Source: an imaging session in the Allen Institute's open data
# The neuron that fired when the work was nearly done

A thirsty mouse was given control of a water spout through one neuron in its motor cortex. The brighter the cell's calcium signal, the faster the spout slid toward the mouth. The mouse won 108 of 129 trials, and on nearly every win the cell gave a large burst at about the moment of reward. It looks like a mouse that has learned to fire a neuron for water.

The order of events says otherwise. The burst came as the tongue reached the spout, when 92% of the journey was already over. The spout had been carried there mainly by small fluctuations that the cell shared with its neighbours. The burst belonged to something else: an orderly sequence that this patch of cortex ran through at a trial's first licks. This session shows that sequence in detail, and shows how a brain-computer interface can pay out steadily with no sign that its neuron is learning.

## The circuit and the task

Layer 2/3 of motor cortex is a recurrent network that combines sensory and frontal inputs and drives the deeper layers, which send commands to the brainstem and spinal cord. Its cells can be conditioned quickly. In the published version of this task, the chosen neuron's activity roughly doubled within 40 trials, few other cells changed, and most of the spout's travel came in the last second before reward (Daie and colleagues, 2026 preprint).

Here, 32 hand-picked cells were imaged 58 times a second, 150 micrometres deep in the primary motor cortex of a three-month-old male mouse. About 100 seconds without a task preceded 25 minutes of trials. Each trial began with a tone. The "conditioned cell" then had ten seconds to bring the spout 7 mm forward, after which a lick released water. The spout's control signal typically followed the cell within about 50 ms. Activity is given as ΔF/F, the fractional rise above resting brightness, so 1.0 is a doubling.

The mouse carried a Cas9 transgene, but the records name no gene edit, calcium indicator or cell type. Nor do they give its training history, although it licked at the right moment from the first trial. All measurements below come from this one session.

## The conditioned cell bursts when the tongue arrives

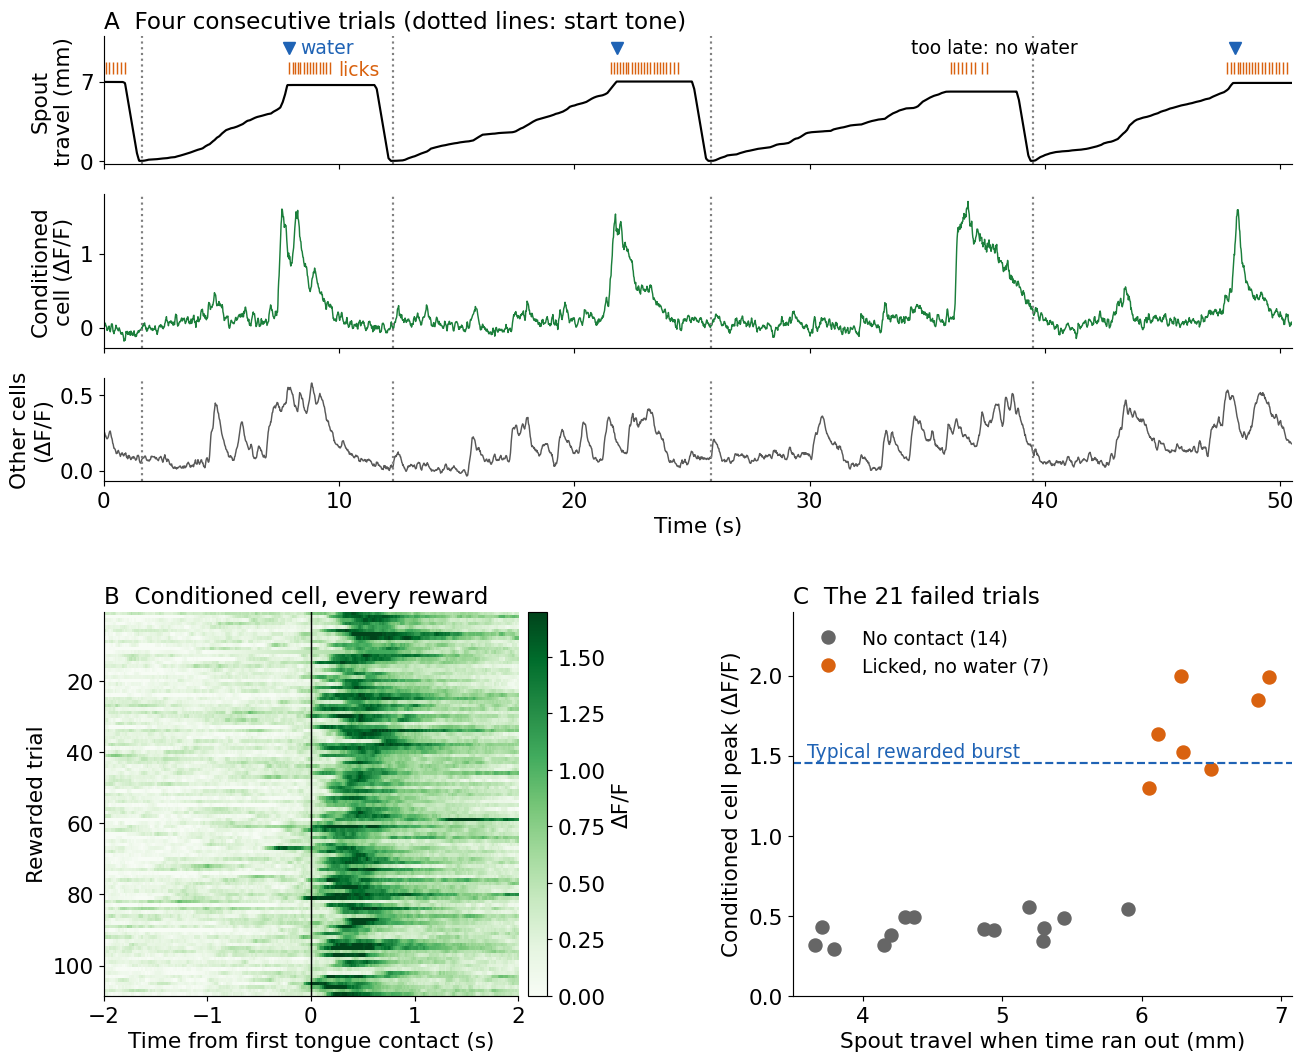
The conditioned cell burst on 103 of the 108 rewarded trials, typically to 1.45 ΔF/F. The burst reached half height a median of 0.14 s after the tongue first touched the spout and peaked at 0.43 s. In 92 of the 103 bursts, contact came before half height. The first trial in panel A is one of the exceptions. The tongue could reach the spout slightly before the end of its travel, so the mouse usually made one or two dry licks, and water followed first contact by 0.30 s.

The failed trials separate licking from reward. On 14 of them the spout stopped short of 6 mm, the tongue never touched it, and the cell never exceeded 0.56. On the other seven the spout stopped just within reach and the mouse licked it without being paid. The cell burst on all seven, to between 1.3 and 2.0. On one of these the spout stood still for 1.6 s before the mouse tried it, and the burst waited for the lick. Neither water nor a moving spout is needed.

Touch alone is not the trigger either. The cell's average signal began to climb about 0.1 s before contact. And when the mouse paused for over half a second after drinking and then resumed licking, which happened 22 times, the cell rose by a median of only 0.04, against 0.93 at the start of a trial's first bout.

The cell therefore seems to mark the opening of an attempt to get water. It probably receives a command for the reach, or for an accompanying posture, reinforced by feedback from the mouth. Brain movement is an unlikely source: sideways shifts, sampled about once a second, nearly always stayed within 2 micrometres, estimated depth was nearly the same during licking as at other times, and other cells dimmed while this one brightened.

## Shared activity moves the spout

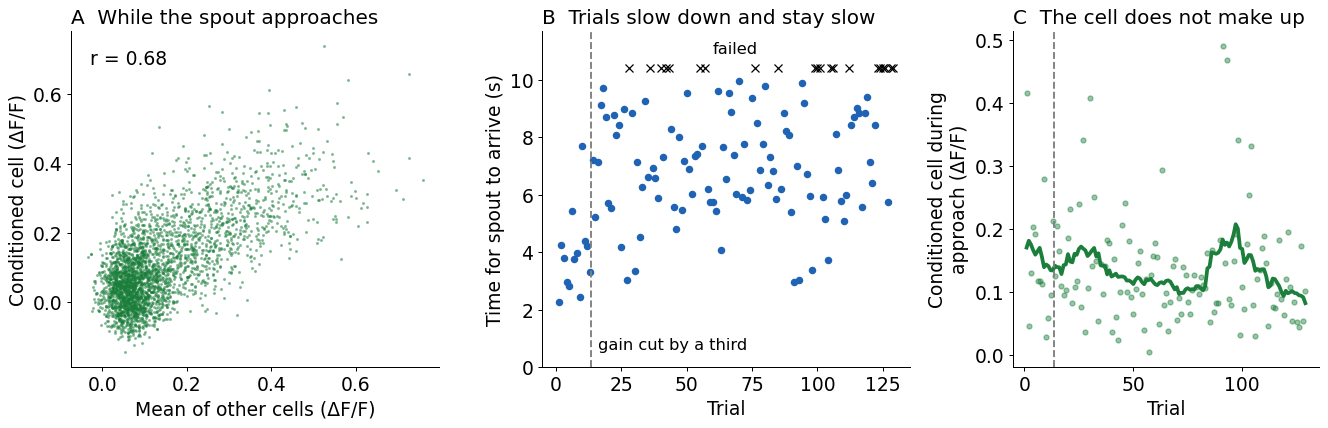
The first tongue contact came with the spout a median of 6.45 mm along its 7 mm track. Only 27% of the travel fell in the last second before reward, unlike the published pattern. The burst usually supplied the final push, reaching half height before the spout arrived in 69 of 103 cases, but it shortened a seven-second trial by only an estimated 0.2 to 0.5 s. Of all the cell's signal above the threshold for moving the spout, 61% came after the spout had arrived or time had run out.

During the approach the conditioned cell averaged little more than 0.1 ΔF/F, and it moved with the crowd. The population rose and fell together in surges about 0.6 s wide, some 18 times a minute. One common pattern accounted for 43% of the variation across cells. The conditioned cell correlated with the mean of the others at 0.68, against less than 0.07 when the two were shifted in time. Its neighbours predicted 66% of its variance on held-out trials. Trials were faster when the neighbours were more active (rank correlation with duration, −0.56), whereas the size of the burst said little about speed (−0.13).

Some shared signal must be stray light from the surrounding mesh of axons and dendrites. The surges were five times larger in the conditioned cell than in a nearly silent cell, but smaller than in 23 of its 31 neighbours, so how much of this signal is its own remains uncertain. A reasonable guess is that the surges accompany fidgeting or brief arousal, which could not be checked here.

The apparatus made these small signals count. Its threshold sat almost exactly at the cell's resting brightness, and even before the task the cell was above it 84% of the time. Upward flickers of measurement noise also advanced the spout while downward flickers cost nothing, so with the cell at rest the spout still crept forward at 0.27 mm per second. That is far too slow to win a trial, and noise added only about 7% of the travel during the approach.

## A harder task did not change the cell

After trial 13 the gain was cut by a third, so that the same activity moved the spout more slowly. Median trial time, counting failures as ten seconds, rose from 3.8 to 7.4 s and did not recover. The conditioned cell averaged 0.16 during the approach before the cut and 0.13 after it, with no upward trend. Its trend ranked 22nd among the 32 cells. Its burst did not grow (1.57 before, 1.44 after).

One change could be mistaken for learning. After the cut, the burst came 0.16 s earlier relative to first contact. But five other lick-related cells moved earlier by 0.09 to 0.17 s as well. The likelier explanation is that the mouse began reaching longer before it touched the slower spout.

The circuit already had these patterns before the day's first trial. Without any task, surges came 19 times a minute, and the same pairs of cells tended to be active together (0.81 correlation between the two sets of pairwise correlations). The conditioned cell gave two full bursts in that period. Both times its neighbours took up the pattern they later showed at the start of licking (correlations of 0.79 and 0.89), although licks were not being recorded. Fed through the harder setting, this short stretch of task-free activity would have delivered the spout in time from 89% of starting points, or 81% of those with no burst to help. The mouse actually succeeded on 82% of trials at that setting.

Performance even sagged, with 12 failures in the last 31 trials against 9 in the preceding 85. The neighbours' activity and the burst were unchanged. About half of the lost signal came from a 1.5% dimming of the cell's resting brightness, which matters when success needs an average only 12% above threshold.

Why no learning in this session? One guess is that the circuit had little error to learn from. Background activity usually sufficed, and the burst preceded water on most trials whether or not it had helped. A rule that strengthens whatever was active just before reward would have favoured what the cell already did.

## Licking begins with a surge, a pause and a second wave

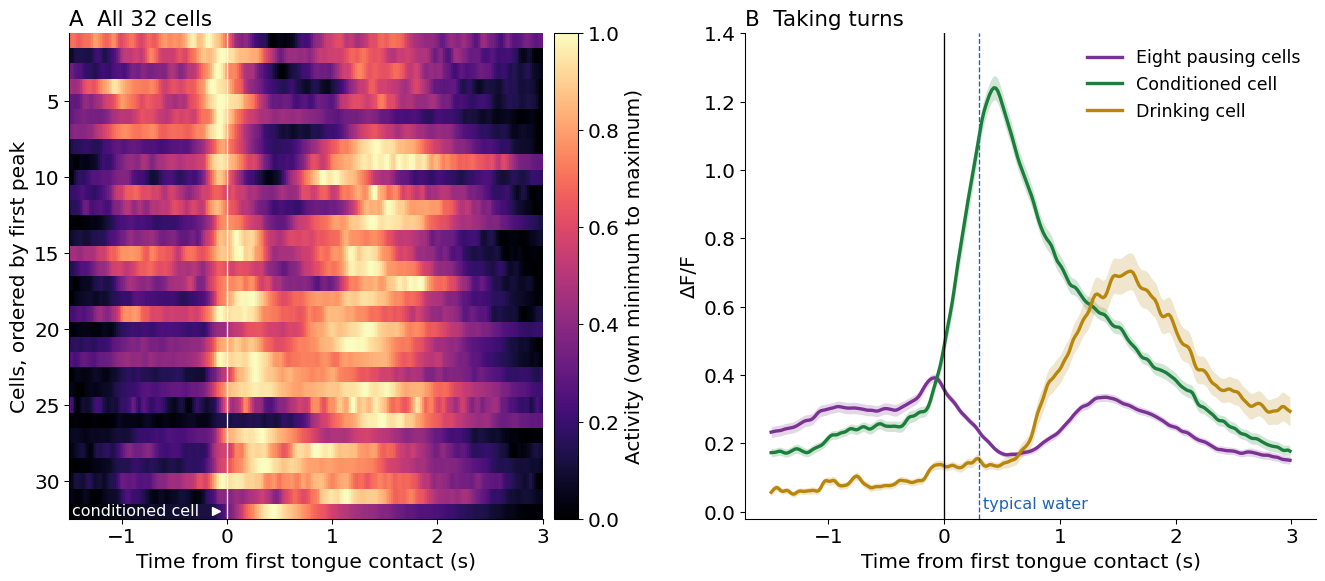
The population moved before the tongue landed. Around first contact, 26 of the 32 cells brightened, reaching half height a median of 0.15 s before contact and the earliest at 0.26 s before. The conditioned cell was the last of the 26 on average, trailing the typical cell by more than a quarter of a second. The order of the cells' peaks repeated between alternate trials (rank correlation 0.72), and panel A shows one half of the trials in the order given by the other.

At contact the population split. Over the next 0.6 s a handful of cells went on rising, including the conditioned cell, while 19 fell. Eight dropped below the level they had held in the last second or so of the approach. These pausing cells went from 0.39 just before contact to 0.16 at 0.65 s after it, even though the mouse was then licking at its fastest. Comparable activity earlier in a trial subsided only to 0.27. The pause is a lull rather than a shutdown, however: it returned them to their average over the whole approach, still above their 0.09 before the tone. Then 23 cells rose again, in a second wave that peaked 1.3 s after first contact and was as large as the first.

Stray light may inflate these counts, but a common glow cannot push two groups of cells in opposite directions at once. Nor is the sequence as a whole a response to reward. The pausing cells fell on all seven unpaid attempts. The second wave reached nearly the same average level without water (0.38 against 0.41), although only four of the seven attempts showed it at the usual time.

The basic rhythm of licking is known to come from the brainstem, with cortex helping to start and steer it. The early cells may help launch the reach, or the bracing that goes with it. Their pause could reflect inhibition recruited by the cells that take over, or simply a body that holds still once the tongue finds its target. Because the tongue leaves the mouth before it touches anything, a lead of 0.15 s does not establish that these cells precede the movement itself.

## Water appears to cut the burst short

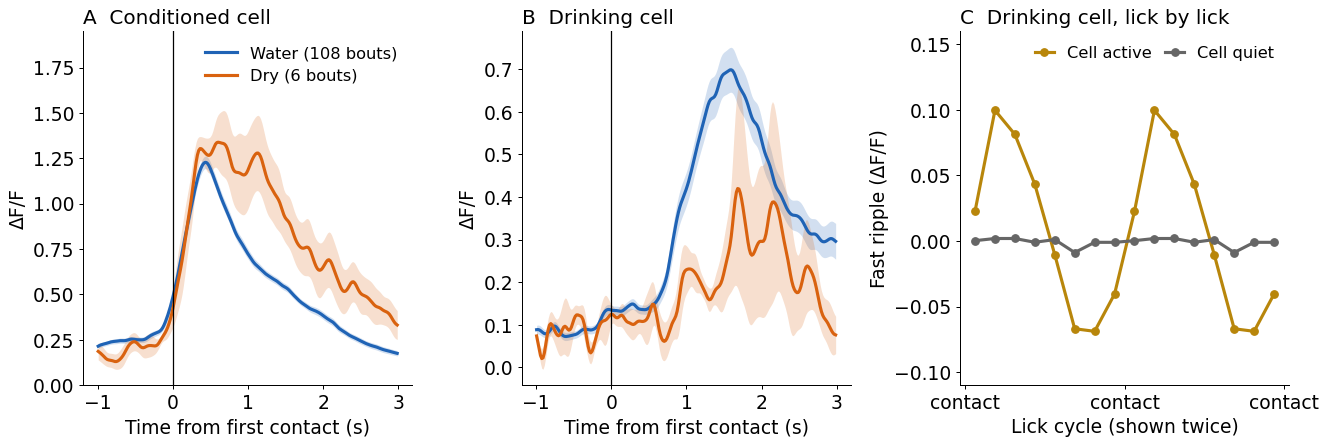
The conditioned cell stayed on longer when licking failed. Rewarded and dry bouts began with almost identical bursts. Between 0.8 and 1.8 s after first contact, however, the cell averaged 0.61 with water and 1.05 without it. It did so although the mouse made fewer contacts in that second when dry, about four against seven. One of the cells that rose alongside it behaved the same way (0.34 against 0.56).

The licks themselves changed when water came. Dry licks touched the spout for 74 ms and recurred every 153 ms. In the first second of drinking they touched for 48 ms and recurred every 124 ms. The mouse seems to switch from probing to lapping, and the conditioned cell seems to belong to the probing.

The probable mechanism is that water in the mouth ends one motor programme and starts another, withdrawing the cell's drive. A pure signal of disappointment fits less well, since the burst begins before the outcome is known. The evidence is thin: only six dry bouts lasted five licks or more, and two of those showed no prolongation. In those bouts the spout was also slightly farther away, so a longer reach could contribute.

## One cell joins late and keeps time with the tongue

A different cell largely ignored the tone, the approach and the first licks. This "drinking cell" switched on a median of 0.8 s after water, well before the last lick at 2.2 s. It exceeded 0.6 ΔF/F after 82 of the 108 rewards, but on only one of the seven unpaid attempts. Those attempts were shorter, and the exception was one of the longest, so sustained licking may matter as well as water. About a fifth of its transients came more than a second from any lick, mostly soon after a bout.

While it was active, its signal rippled at the rate of licking, about seven cycles a second, and crested just after each contact. The ripple measured 0.17 from trough to peak. Thirteen other cells had a detectable ripple, none more than 40% as strong over all licks, and those small ones could be tissue movement.

Movement is a poorer explanation for the drinking cell. Its ripple all but vanished, to 0.01, when the mouse licked and the cell was quiet, though a movement artefact would also shrink as a cell dims. More tellingly, at equal brightness the ripple was twice as deep while the signal was climbing as while it was fading, as expected if spikes were adding calcium on each lick. The cell probably receives a rhythmic input from the tongue or jaw that drives it mainly once drinking is under way. Activity tied to consumption and to the lick rhythm is known in rat prefrontal cortex (Horst and Laubach, 2013). Whether this cell follows fluid in the mouth, a particular tongue stroke or preparation to swallow is open.

## The tone leaves a small mark

The start of a trial reached the network quickly. Twenty-three cells brightened after the tone, and the population was halfway to its peak in about 60 ms. The response was only about 0.06 ΔF/F, both in the population and in the conditioned cell, and its size did not predict how fast the trial would go. It may be a brief alerting input or a twitch. In visual cortex, much sound-evoked activity can be predicted from small body movements (Bimbard and colleagues, 2023). The spout also stopped retracting and restarted at about this time, so the sound need not be the only cause.

The population showed no clear memory of the last outcome. In the second before the next tone, the other cells did average 0.16 after a failure and 0.10 after a reward. But the apparatus waited for the conditioned cell to quieten only after rewards, and at an equal delay from the end of the trial the gap shrank to an unreliable 0.17 against 0.14. Much of the excess followed failures on which the mouse had just licked the dry spout. At the harder setting the mouse won 60% of trials after a failure and 86% after a success, a gap that was not reliable once the late clustering of failures was allowed for. The next burst was unchanged.

## A busy cell that the task barely explains

The timing of tones, licks, water and spout retraction explained 69% of the conditioned cell's variance on held-out trials, but only 15% for the median cell. Most activity here, as measured, follows something other than the recorded task events.

The extreme case was a cell with 138 large transients, averaging 1.3 ΔF/F, of which the task explained 1% of the variance. It also stood largely apart from the shared surges, correlating with other cells at 0.14 where a typical pair reached 0.40. Even so, it was one of the pausing cells. Only two of its transients peaked in the 0.8 s after first contact, where eight or nine would be expected by chance. It was also more active before tones that followed a failure (0.35 against 0.13).

It may follow a movement of the paw or trunk that the mouse suspends when it starts to lick. The start of licking organised this patch of cortex more strongly than the tone did, and the interface happened to be wired to one of the last cells in the sequence.

